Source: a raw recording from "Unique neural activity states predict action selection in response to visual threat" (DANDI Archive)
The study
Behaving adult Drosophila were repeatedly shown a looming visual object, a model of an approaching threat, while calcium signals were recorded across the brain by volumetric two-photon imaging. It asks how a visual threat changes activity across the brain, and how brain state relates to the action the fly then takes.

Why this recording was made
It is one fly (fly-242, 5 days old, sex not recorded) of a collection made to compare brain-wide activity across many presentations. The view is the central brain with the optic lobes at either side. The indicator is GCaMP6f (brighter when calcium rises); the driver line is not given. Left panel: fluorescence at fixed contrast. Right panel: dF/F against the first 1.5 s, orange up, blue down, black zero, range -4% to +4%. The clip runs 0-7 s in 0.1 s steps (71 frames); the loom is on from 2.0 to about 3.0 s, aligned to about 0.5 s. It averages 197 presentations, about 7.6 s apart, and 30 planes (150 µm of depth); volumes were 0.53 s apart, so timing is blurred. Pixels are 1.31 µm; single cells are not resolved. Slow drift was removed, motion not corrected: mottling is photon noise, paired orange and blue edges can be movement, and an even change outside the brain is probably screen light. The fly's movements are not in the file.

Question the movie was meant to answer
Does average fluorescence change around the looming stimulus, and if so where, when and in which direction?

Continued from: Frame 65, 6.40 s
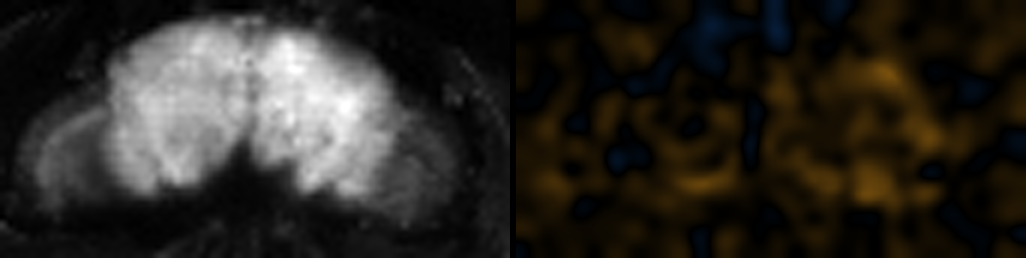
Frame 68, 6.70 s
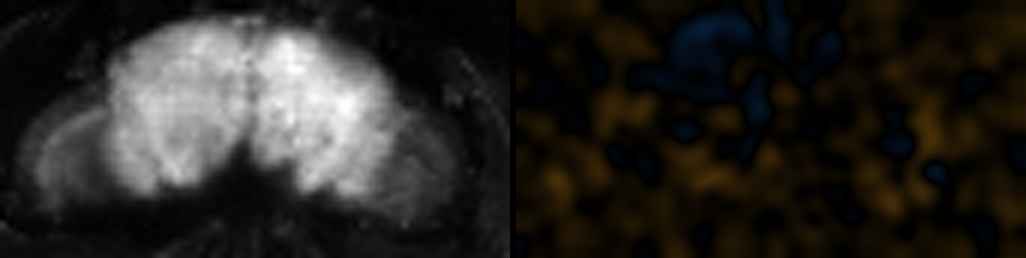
The brighter hemisphere's weak rise is now almost gone, so the central brain on that side is returning to its pre-threat level about 3.7 s after the nominal loom end. Its lateral shoulder and ventral lobes fade steadily from 6.4 to 6.7 s, leaving patches no stronger than those outside the brain, plus a small dip in the lateral interior. A brief rebound of ongoing activity or a transient posture change would both fit.

The dimmer hemisphere's dip near the convex margin widens inward until it covers much of the tissue there, with weaker dips at the midline and across it. The narrow rise at the concave margin fades but remains, so a reversed edge shift of about 0.1 µm still accounts for part of the pattern, though not for all of the inward spread. Movement in depth or a modest local calcium fall is possible. With looms about 7.6 s apart, a loom-locked dip should disappear within roughly another second. The former looming foci remain silent.

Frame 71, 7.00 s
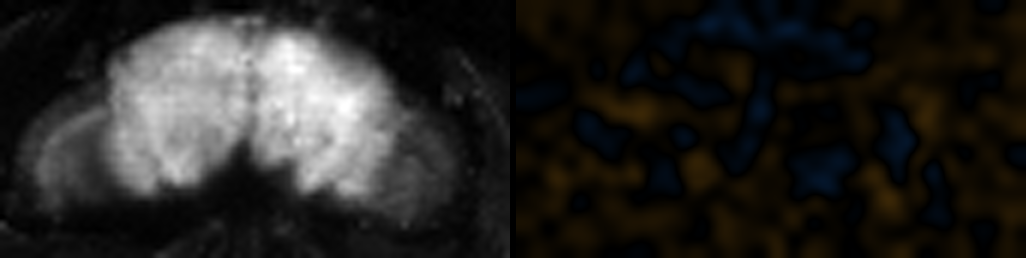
The brain ends this clip close to its pre-threat level, about 4 s after the nominal loom end, with no renewed looming response. The dimmer hemisphere's dip hollows out from its interior, leaving a thin band along the convex margin that crosses the midline, so the local calcium fall I allowed at 6.70 s is less likely than displacement of the brain's edge.

Small dips meanwhile grow in the brighter hemisphere's medial ventral tissue and at its lateral side. They replace the weak rise seen there around 6.0 s, so that rise was brief. Loss at both convex and concave margins does not fit one sideways shift; noise, movement in depth or small fluctuations in ongoing activity could contribute.

Across the clip, the best-supported neural event is the paired lateral excitation with simultaneous optic-lobe rises, peaking near 3.0-3.2 s and gone by 3.9 s. The weaker, broader decrease that followed is too widespread for a sideways shift alone and may be suppression, but without the fly's movements this average cannot exclude motion in depth.

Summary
In flies, optic-lobe circuits detect expanding edges, and projection neurons carry that signal to the lateral central brain (PMC5293491), where it can reach descending neurons that drive action. This average shows a brief excitation compatible with that route. Before the loom, dF/F was weak and patchy, with an edge-like pattern from about 1.2 s that is partly a brain shift of about 0.1 µm. From 2.3 s, a dip shared with the dark surroundings, deepest at 2.9 s, probably reflected dimming screen light. Paired lateral foci emerged at 2.6-2.8 s and were clear by 3.0 s; both optic lobes rose with them, masked at first by that dip. The brighter side peaked at about 3.0 s and the dimmer side at 3.1-3.2 s. Both were subsiding by 3.4 s and almost gone by 3.9 s, about as expected for GCaMP6f clearing after firing ends. A weaker decrease, first strongest beside the midline notch, spread through both central hemispheres, was deepest near 3.8 s, persisted more shallowly at 4.2-5.2 s and mostly cleared by 5.6 s. A faint rise, mainly in the brighter hemisphere, passed near 6.0 s, and the brain ended close to baseline.

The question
Yes, average fluorescence changes, but the movie answers the question only partly. The increase is clear: it occupies the lateral central brain and a site in each optic lobe, begins at 2.6-2.8 s, peaks near 3.0-3.2 s and ends by about 3.9 s. The 2.70, 3.00, 3.20 and 3.40 s frames show it best, and 0.00 s is the reference. Optic-lobe rises look small, but set against the dimmed surroundings and their own low fluorescence they reach about 3%, similar to the weaker central focus. Four other flies of the collection also show lateral and optic-lobe rises at this time. A decrease follows in medial and then broader central tissue (3.40-5.20 s), but its neural origin is unresolved and it is not general: two other flies fall only slightly and two stay above reference. Onset is uncertain by about half a second. These averages cannot identify cells, relate activity to action or show how often single looms evoke the response.

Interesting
1. The lateral response is unequal. The brighter hemisphere's focus is stronger at 2.70 s, but the dimmer side's dominates from 3.00 s. Object position, posture or sampling order could explain this, and looming information can cross between sides in other flies (PMC10263144). I am confident of the difference, not of its cause. Swapping the loom's side and reversing plane order would test it.

2. A weak decrease outlasts excitation by over a second. Medial tissue that was never clearly excited falls lowest, and the responding optic-lobe sites also dip below reference. This could be inhibition or reduced ongoing activity. Confidence is low to moderate: a shift of about 0.2 µm toward the convex edge accompanies it and explains part of the pattern, though not the interior fall, and movement in depth is untested. A calcium-insensitive red reference, movement tracking and blank trials could separate these; blocking inhibitory transmission would then test the mechanism.

3. Excitation in this fly is compact and brief rather than brain-wide, whereas one other fly shows a rise across the whole central brain. Terminals of looming-sensitive projection neurons and their targets are candidates. I am fairly confident of the localisation in this average, but the cell identity is a guess. Plane-resolved maps registered to an atlas, then imaging or silencing LC4 and LPLC2, would test it.

